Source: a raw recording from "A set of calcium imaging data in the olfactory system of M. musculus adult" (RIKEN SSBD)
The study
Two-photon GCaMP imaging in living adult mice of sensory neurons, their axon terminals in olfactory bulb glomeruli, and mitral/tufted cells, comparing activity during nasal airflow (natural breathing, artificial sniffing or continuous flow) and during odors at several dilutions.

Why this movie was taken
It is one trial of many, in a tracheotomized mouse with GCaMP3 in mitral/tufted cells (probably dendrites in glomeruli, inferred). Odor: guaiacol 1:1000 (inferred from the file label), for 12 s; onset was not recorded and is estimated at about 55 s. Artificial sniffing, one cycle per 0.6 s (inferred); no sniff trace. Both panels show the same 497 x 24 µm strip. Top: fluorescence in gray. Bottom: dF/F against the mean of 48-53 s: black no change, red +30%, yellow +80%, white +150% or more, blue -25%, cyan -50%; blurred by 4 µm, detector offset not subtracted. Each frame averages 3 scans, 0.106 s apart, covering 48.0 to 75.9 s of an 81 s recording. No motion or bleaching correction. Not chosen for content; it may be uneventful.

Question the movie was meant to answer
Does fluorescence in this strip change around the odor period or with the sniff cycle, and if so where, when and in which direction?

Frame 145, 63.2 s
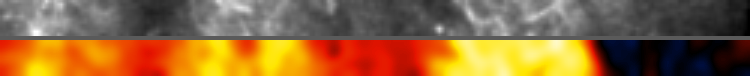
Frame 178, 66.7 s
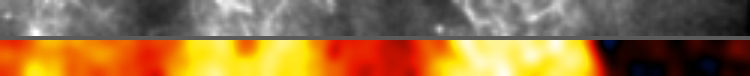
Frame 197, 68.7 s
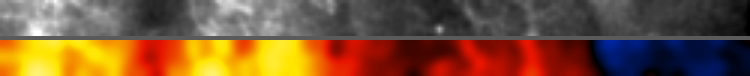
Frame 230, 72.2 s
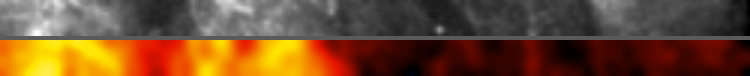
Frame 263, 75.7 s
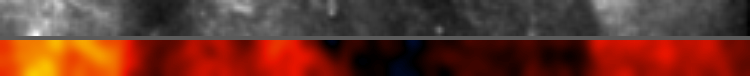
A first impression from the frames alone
One glomerular territory dips and then rebounds at odor offset while its co-activated partner simply collapses. For 12 s the two strong territories fire together on every sniff. After about 67.2 s they part: the tufts toward the far end fall to about 25% by 68.6 s, while the left tufts dip to about 34% at 68.0 s, climb back to about 76-85% and stay high for seconds. The notes record the same dip and rebound in three repeats. A single decaying input, or slow GCaMP3 decay, does not predict a dip followed by a rise. Inference: the left territory may sum a fast odor-locked component that ends at offset and a slower component that is unmasked or disinhibited. Tufts driven by falling concentration, or released from inhibition by the collapsing neighbour, are alternatives.

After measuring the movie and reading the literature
A smell centre refires off-beat after odor ends
In all four recordings of one spot in a mouse's olfactory bulb, activity driven by a 12-second odor fell when the odor ended, then rose again within about two seconds, pulsing at a different point in each sniff.

What cannot be tested comes first: there are no blanks, other odors, dilutions, sensory-axon movies or odor traces, and all four movies show one field with one odor, probably in one animal. The result is a repeatable event in one territory, without an established cause.

Two neighboring patches of mitral/tufted dendrites, B and D, fire together on every artificial sniff during 12 s of guaiacol. In 4 of 4 trials they part when it ends. B falls to 0.28-0.33 of its last volley, then returns to 0.73-0.85 of it at 2-3 s; D only decays. A trial with odor 1.1 s later has its rebound later too. Every B pixel rebounds and no D pixel does. The first reader's observation is confirmed.

Two things were missing from it. Region A steps up around offset in 4 of 4 trials. And the rebound is not the old response returning: B's sniff phase changes by about 0.6 cycle in 4 of 4 trials, while E's moves by less than 0.1. The new phase is the same early and late, and in every row of B.

Could processing have made this? Frames average 3 scans, giving nearly six samples per sniff, identical before and after offset, so averaging cannot shift phase at offset. The excerpt ends before B is back at baseline, so its full decay is unseen. The strip has no motion correction, but sniff-locked movement is 0.06-0.22 px, and C and the dark gap show almost no post-odor modulation. The 24 µm strip cannot separate intermingled dendrites, and the unsubtracted offset affects amplitudes, not phase.

The simplest account is an early drive shared with D that ends, and a later-phase drive that appears. Against it, the subtraction depends on scaling, B falls slightly further than D in 4 of 4 trials, and the remainder is higher at odor onset; the dip may include extra inhibition. Release from inhibition fits A's step and E's recovery, but only by correlation. Fading odor driving B later in the sniff is nearly as likely, though D drifts earlier as odor leaves. A nasal metabolite is possible.

The nearest paper opened, PMC13066794, already describes offset responses in mitral/tufted glomeruli and proposes release from inhibition. What is left is the dip, rebound and phase change within one odor-excited territory. The likely source paper, on phase coding, could not be read and may show it. I score this as a new case of a known kind.

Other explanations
1. Falling concentration: B responds later in the sniff to residual dilute odor. For: sniff-locked, decays over seconds; lower concentration can delay responses. Against: over half a cycle is a large delay, and D drifts earlier, not later, as odor leaves. Not testable without an odor trace or dilutions. About 35%, may combine with release.
2. Slow nasal metabolite or desorbed odor. For: A rises slowly and persists; metabolite responses are delayed and weakly modulated. Against: it should build during odor, yet B - kD is level in the last 8 s and jumps afterwards; no guaiacol passage was returned. About 15% as main cause.
3. Two dendrite sets or overlapping glomeruli. Against separate areas: all B pixels rebound, maps correlate 0.72-0.84. For: the rebound/odor ratio map is reproducible (0.70-0.91), so mild heterogeneity is real. Intermingled dendrites are not excluded. About 10%.
4. Second odor pulse of similar strength. Against: D and C keep falling. Under 5%; a weak pulse is rival 1.
5. Motion, focus, saturation or spill from A. Against: sub-pixel sniff motion, post-odor modulation of C and the dark gap at most 0.023 against 0.12-0.135 in B, A's modulation smaller than B's. Under 3%.
6. Slow GCaMP3 decay: cannot rise after a dip. Rejected.

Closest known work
Nearest: PMC13066794 (opened at search passages). Mitral/tufted glomerular dendrites in mice show offset responses anticorrelated with odor responses; release from inhibition proposed. Same: compartment, post-odor excitation, mechanism offered. Left as new: an odor-excited glomerulus that dips, rebounds to its odor mean and changes sniff phase; searching sniff and respiration returned no phase result.
PMC13684750 (opened at passages): nasal metabolites give delayed, out-of-phase, weakly modulated glomerular responses. Differs: compares odors, not offset.
PMC11908152 (opened at passages): sensitive mitral/tufted glomeruli weaken at high concentration through interglomerular inhibition. Differs: concentration series; no offset passage returned.
PMC3578271 (opened at passages): juxtaglomerular OFF cells. Differs: cell type.
PMC6397952 (opened at passages): mitral/tufted units signalling concentration decrements. Differs: spikes, twofold steps.
PMC4672005 (opened at passages): relative latency compared across concentrations. Differs: no offset rebound in passages.
PMC7378796 (opened at passages): sniff-locking; no offset passage.
PMC5719977 (opened at passages): adaptation to background odor; no rebound passage.

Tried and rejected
Indicator decay, motion or focus, saturation, spill from A and a strong second pulse as explanations. Spatially separate fast and rebound areas in B: not seen. The claim that the dip is only shared decay: weakened, because it holds only for k near 0.7-0.9. Registration at the D/E edge: discarded as false. A's steady slow rise up to offset: its slope over the last 3 s varies between trials (-0.03 to +0.06 per s), so only the step is claimed. One-second phase windows near +1 s mix both drives and are not used for exact switch time.

